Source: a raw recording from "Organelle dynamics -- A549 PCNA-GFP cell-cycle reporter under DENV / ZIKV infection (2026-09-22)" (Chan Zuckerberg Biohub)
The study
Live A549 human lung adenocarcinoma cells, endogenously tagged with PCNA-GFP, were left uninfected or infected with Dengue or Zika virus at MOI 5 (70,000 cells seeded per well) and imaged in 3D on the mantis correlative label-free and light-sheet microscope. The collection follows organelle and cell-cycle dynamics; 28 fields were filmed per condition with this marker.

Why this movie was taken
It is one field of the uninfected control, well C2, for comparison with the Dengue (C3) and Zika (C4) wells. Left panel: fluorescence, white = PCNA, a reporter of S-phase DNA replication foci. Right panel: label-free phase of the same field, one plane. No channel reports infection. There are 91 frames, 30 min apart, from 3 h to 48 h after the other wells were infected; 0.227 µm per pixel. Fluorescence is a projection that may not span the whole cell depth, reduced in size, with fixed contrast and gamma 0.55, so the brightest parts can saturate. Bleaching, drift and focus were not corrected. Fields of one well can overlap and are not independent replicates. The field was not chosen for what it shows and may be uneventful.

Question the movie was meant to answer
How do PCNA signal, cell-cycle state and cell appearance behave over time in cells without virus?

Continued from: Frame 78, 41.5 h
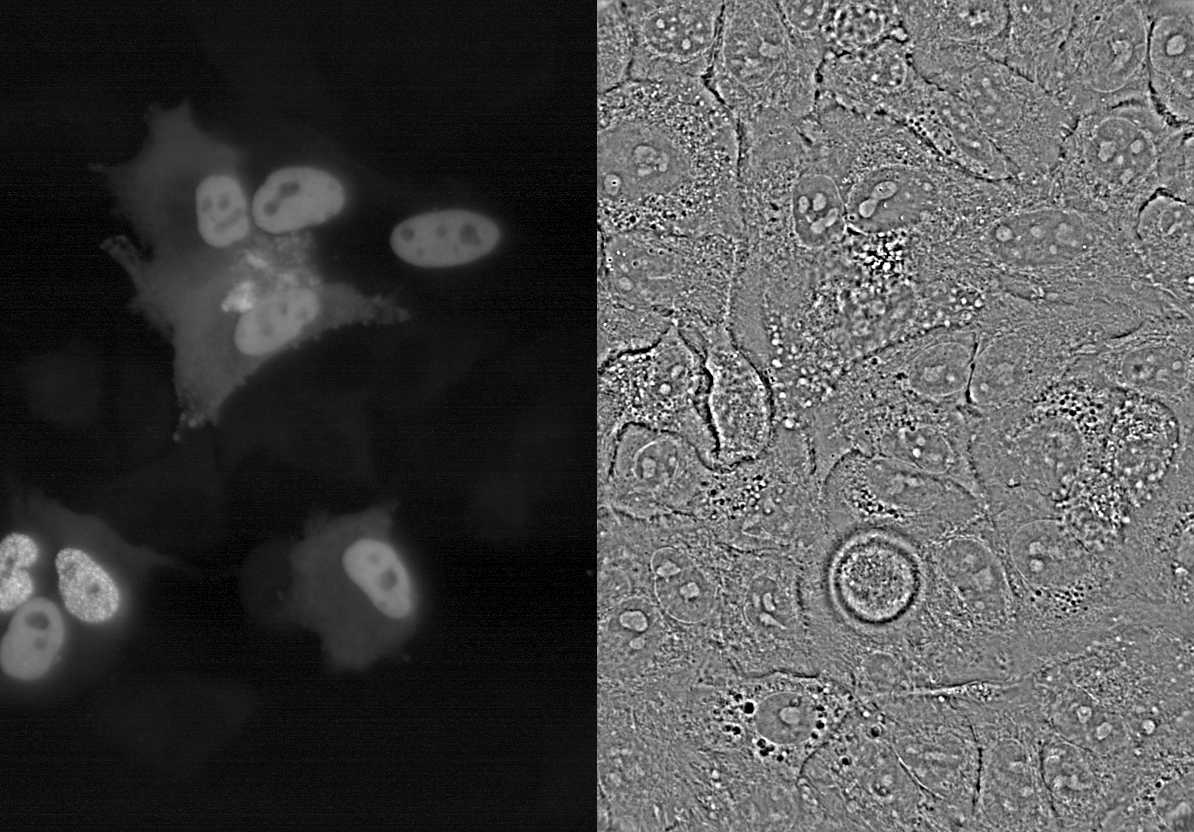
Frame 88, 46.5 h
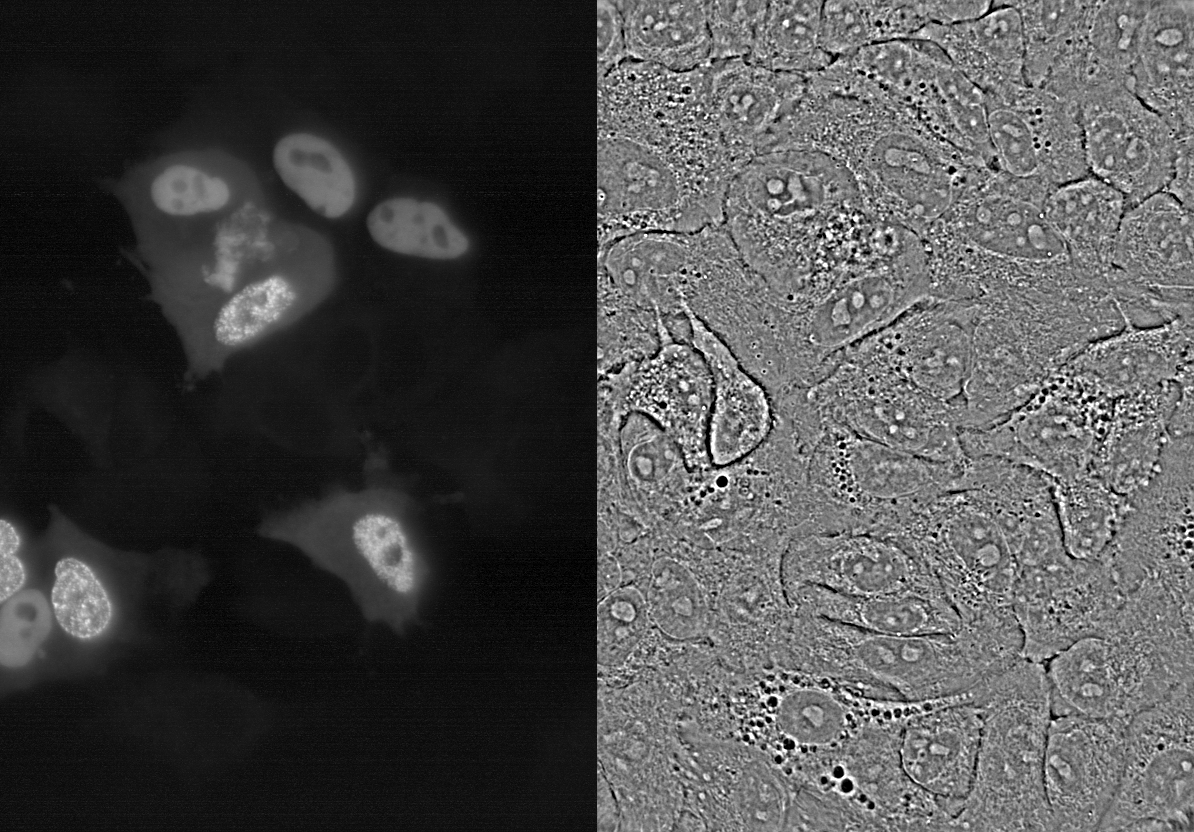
Two more tagged nuclei enter S phase. The lone lower daughter, born at 16.5 h, has smooth PCNA at 44 h and uneven foci by 44.5 h, which become denser by 46.5 h, so it replicates after about 28 h without foci and was not permanently arrested. In the 35.5 h pair, the lower nucleus is smooth at 45.5 h but full of foci by 46 h, about 10.5 h after division. The upper one has none. Between 43.5 and 45.5 h a thin line and a step in PCNA brightness cross the cytoplasm between these nuclei, as expected where two cells meet. Together with the lag, since nuclei sharing cytoplasm usually start replication together in other work, this favours two sisters over one binucleate cell, without excluding a fold or thickness change.

Both replicating left-edge nuclei stay in S; the fully visible one has coarser, rim-enriched foci, fitting mid S. Three older daughters remain smooth. The remnant's PCNA clumps dim but persist, so any digestion is incomplete.

The round cell was mitotic: two bodies at 42 h become flat, nucleated neighbours by 44 h. A cell near the right edge rounds at 44 h and is two blebbing bodies at 44.5 h; a paired rounding at the upper right at 45 h re-spreads within 30 min, probably another division.

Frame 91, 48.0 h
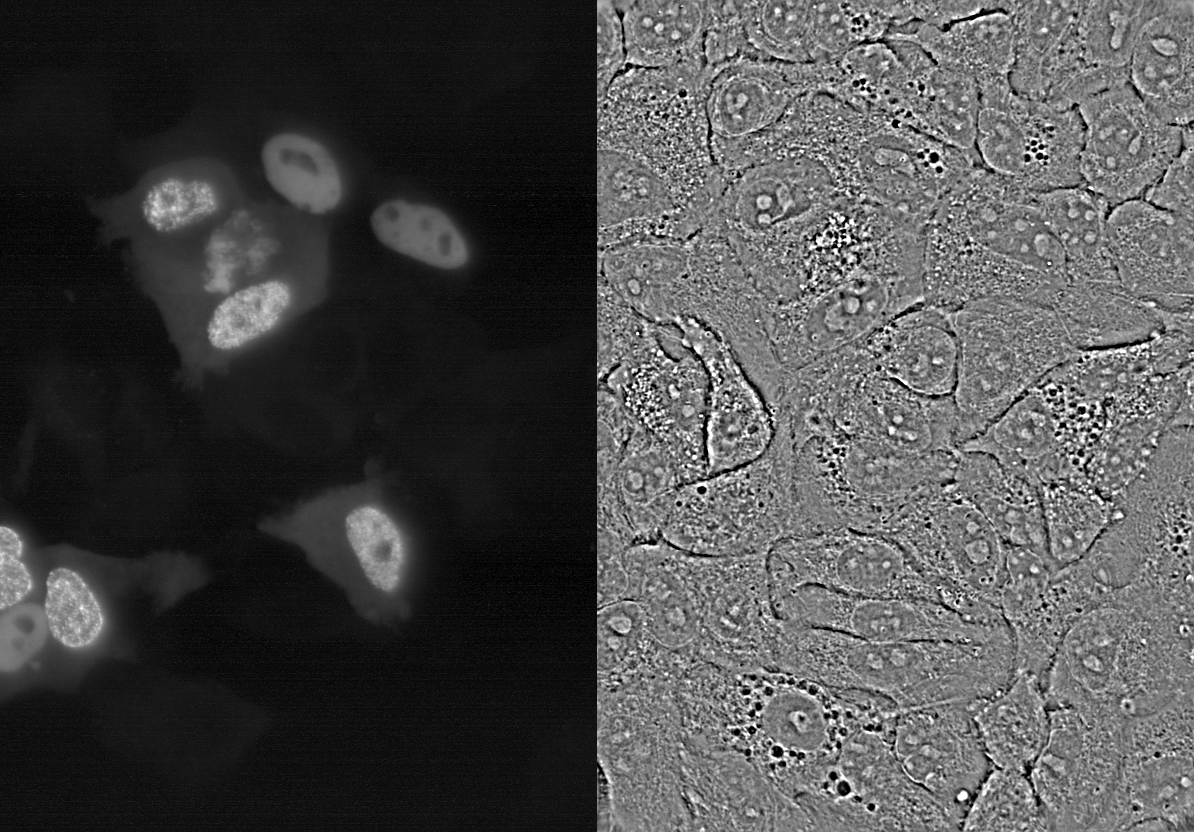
The upper nucleus of the 35.5 h pair now enters S phase, about 12 h after division: its PCNA is smooth at 47 h but gathered into discrete foci by 47.5 h. It trails its sister by about 1.5 h. Sister cells often start replication close together, and a binucleate cell with slightly staggered nuclei would look the same, so this lag alone decides little; the border seen between them at about 44–45 h is the better argument for two cells. The lower nucleus and the lone lower daughter show finer, denser foci, probably as more origins fire in early S.

Both left-edge sisters born at 28 h are still replicating, the later starter after about 9.5 h. Three older daughters remain smooth, one 31.5 h and two 35.5 h after division, so a very long G1 or quiescence is likely. The remnant's clumps persist.

At the bottom, a PCNA-dark cell rounds at 47.5 h on retraction fibres and is two small bodies by 48 h, probably fresh daughters. The uninfected layer thus still replicates and divides at the end, despite crowding and unequal cycle timing.

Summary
PCNA clamps DNA polymerase to its template, so these uninfected A549 nuclei showed smooth PCNA in G1 and G2, foci in S phase and cell-wide PCNA in mitosis. Four tagged cells were followed to division. Two, already replicating at 3 h, passed through coarse late-S foci, smoothed by about 8.5 and 11.5–12.5 h, and divided by 12.5 and 16.5 h. The lobed nucleus replicated from about 7 to 24.5 h and divided by 28 h. The upper-left nucleus replicated from 13 to 28.5 h and divided by 35.5 h. Daughters blebbed, spread and concentrated PCNA in new nuclei, probably by import. Five of the eight entered S phase: both 28 h sisters at 35 and 38.5 h, one 16.5 h daughter at 44.5 h, and the 35.5 h pair at 46 and 47.5 h. The other 16.5 h daughter and both 12.5 h daughters stayed smooth. One tagged cell rounded, blebbed and probably died, its remnant persisting beside the last pair. Meanwhile weakly labelled cells kept dividing, filling the gaps.

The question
Partly answered. The movie clearly shows how PCNA tracks the cycle without virus: foci at 3, 15, 25.5 and 48 h, smoothing after late S (8.5, 24.5 and 28.5 h), and dispersal at mitosis (12, 15.5, 27.5 and 35.5 h). From loss of late-S clusters to mitosis, G2 lasted 3–4 h in three cells and about 6.5 h in one. From division to first foci, G1 lasted 7–12 h in four daughters, 28 h in one and more than 31 h in three. Cells changed from sparse to confluent; rounding, blebbing, one probable death and, by 48 h, dark perinuclear vacuoles or droplets all occurred without virus. Population rates remain unknown, because few cells are visibly tagged, most are weak or dark, and smooth PCNA cannot separate G1, G2 and quiescence without history. Comparison with infection needs the other wells.

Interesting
1. S phase took about 17.5 and 15.5 h in the two cells seen from start to finish, yet their G2 lasted about 3 and 6.5 h. Replication stress, abnormal DNA content or light exposure could contribute. The timing is fairly certain, the cause unknown. Test with DNA-content and γH2AX staining, and fewer exposures.

2. The probable dying remnant ended between the 35.5 h daughters and broke into clumps. They may have engulfed it; cell-in-cell structures lengthen mitosis and disturb cytokinesis in mouse brain progenitors [PMC9816111]. Here a thin border and brightness step between the daughters at about 44–45 h suggest that division was completed, and the clumps first brightened, arguing against rapid acidification. Confidence is low for engulfment, moderate for two cells. Test with membrane and lysosome markers in 3D.

3. G1 length was similar within most sister pairs but differed between them: 7 and 10.5 h (28 h pair), 10.5 and 12 h (35.5 h pair), 28 and over 31.5 h (16.5 h pair), over 35.5 h in both (12.5 h pair). In other cells, sisters' G1 lengths correlate and p21 raised by S-phase damage is inherited [PMC5364389]; about a fifth of A549 cells lower CDK2 activity after mitosis, depending on p21 [PMC11876327]. Yet the mother with the 17.5 h S phase had the earliest-starting daughters, and the later-born pairs, in the denser layer, started sooner, so neither slow replication nor crowding is a simple explanation. Confidence is moderate for the pattern in four families, low for the cause. Test with a CDK2 sensor, p21 staining and many lineages at controlled density.

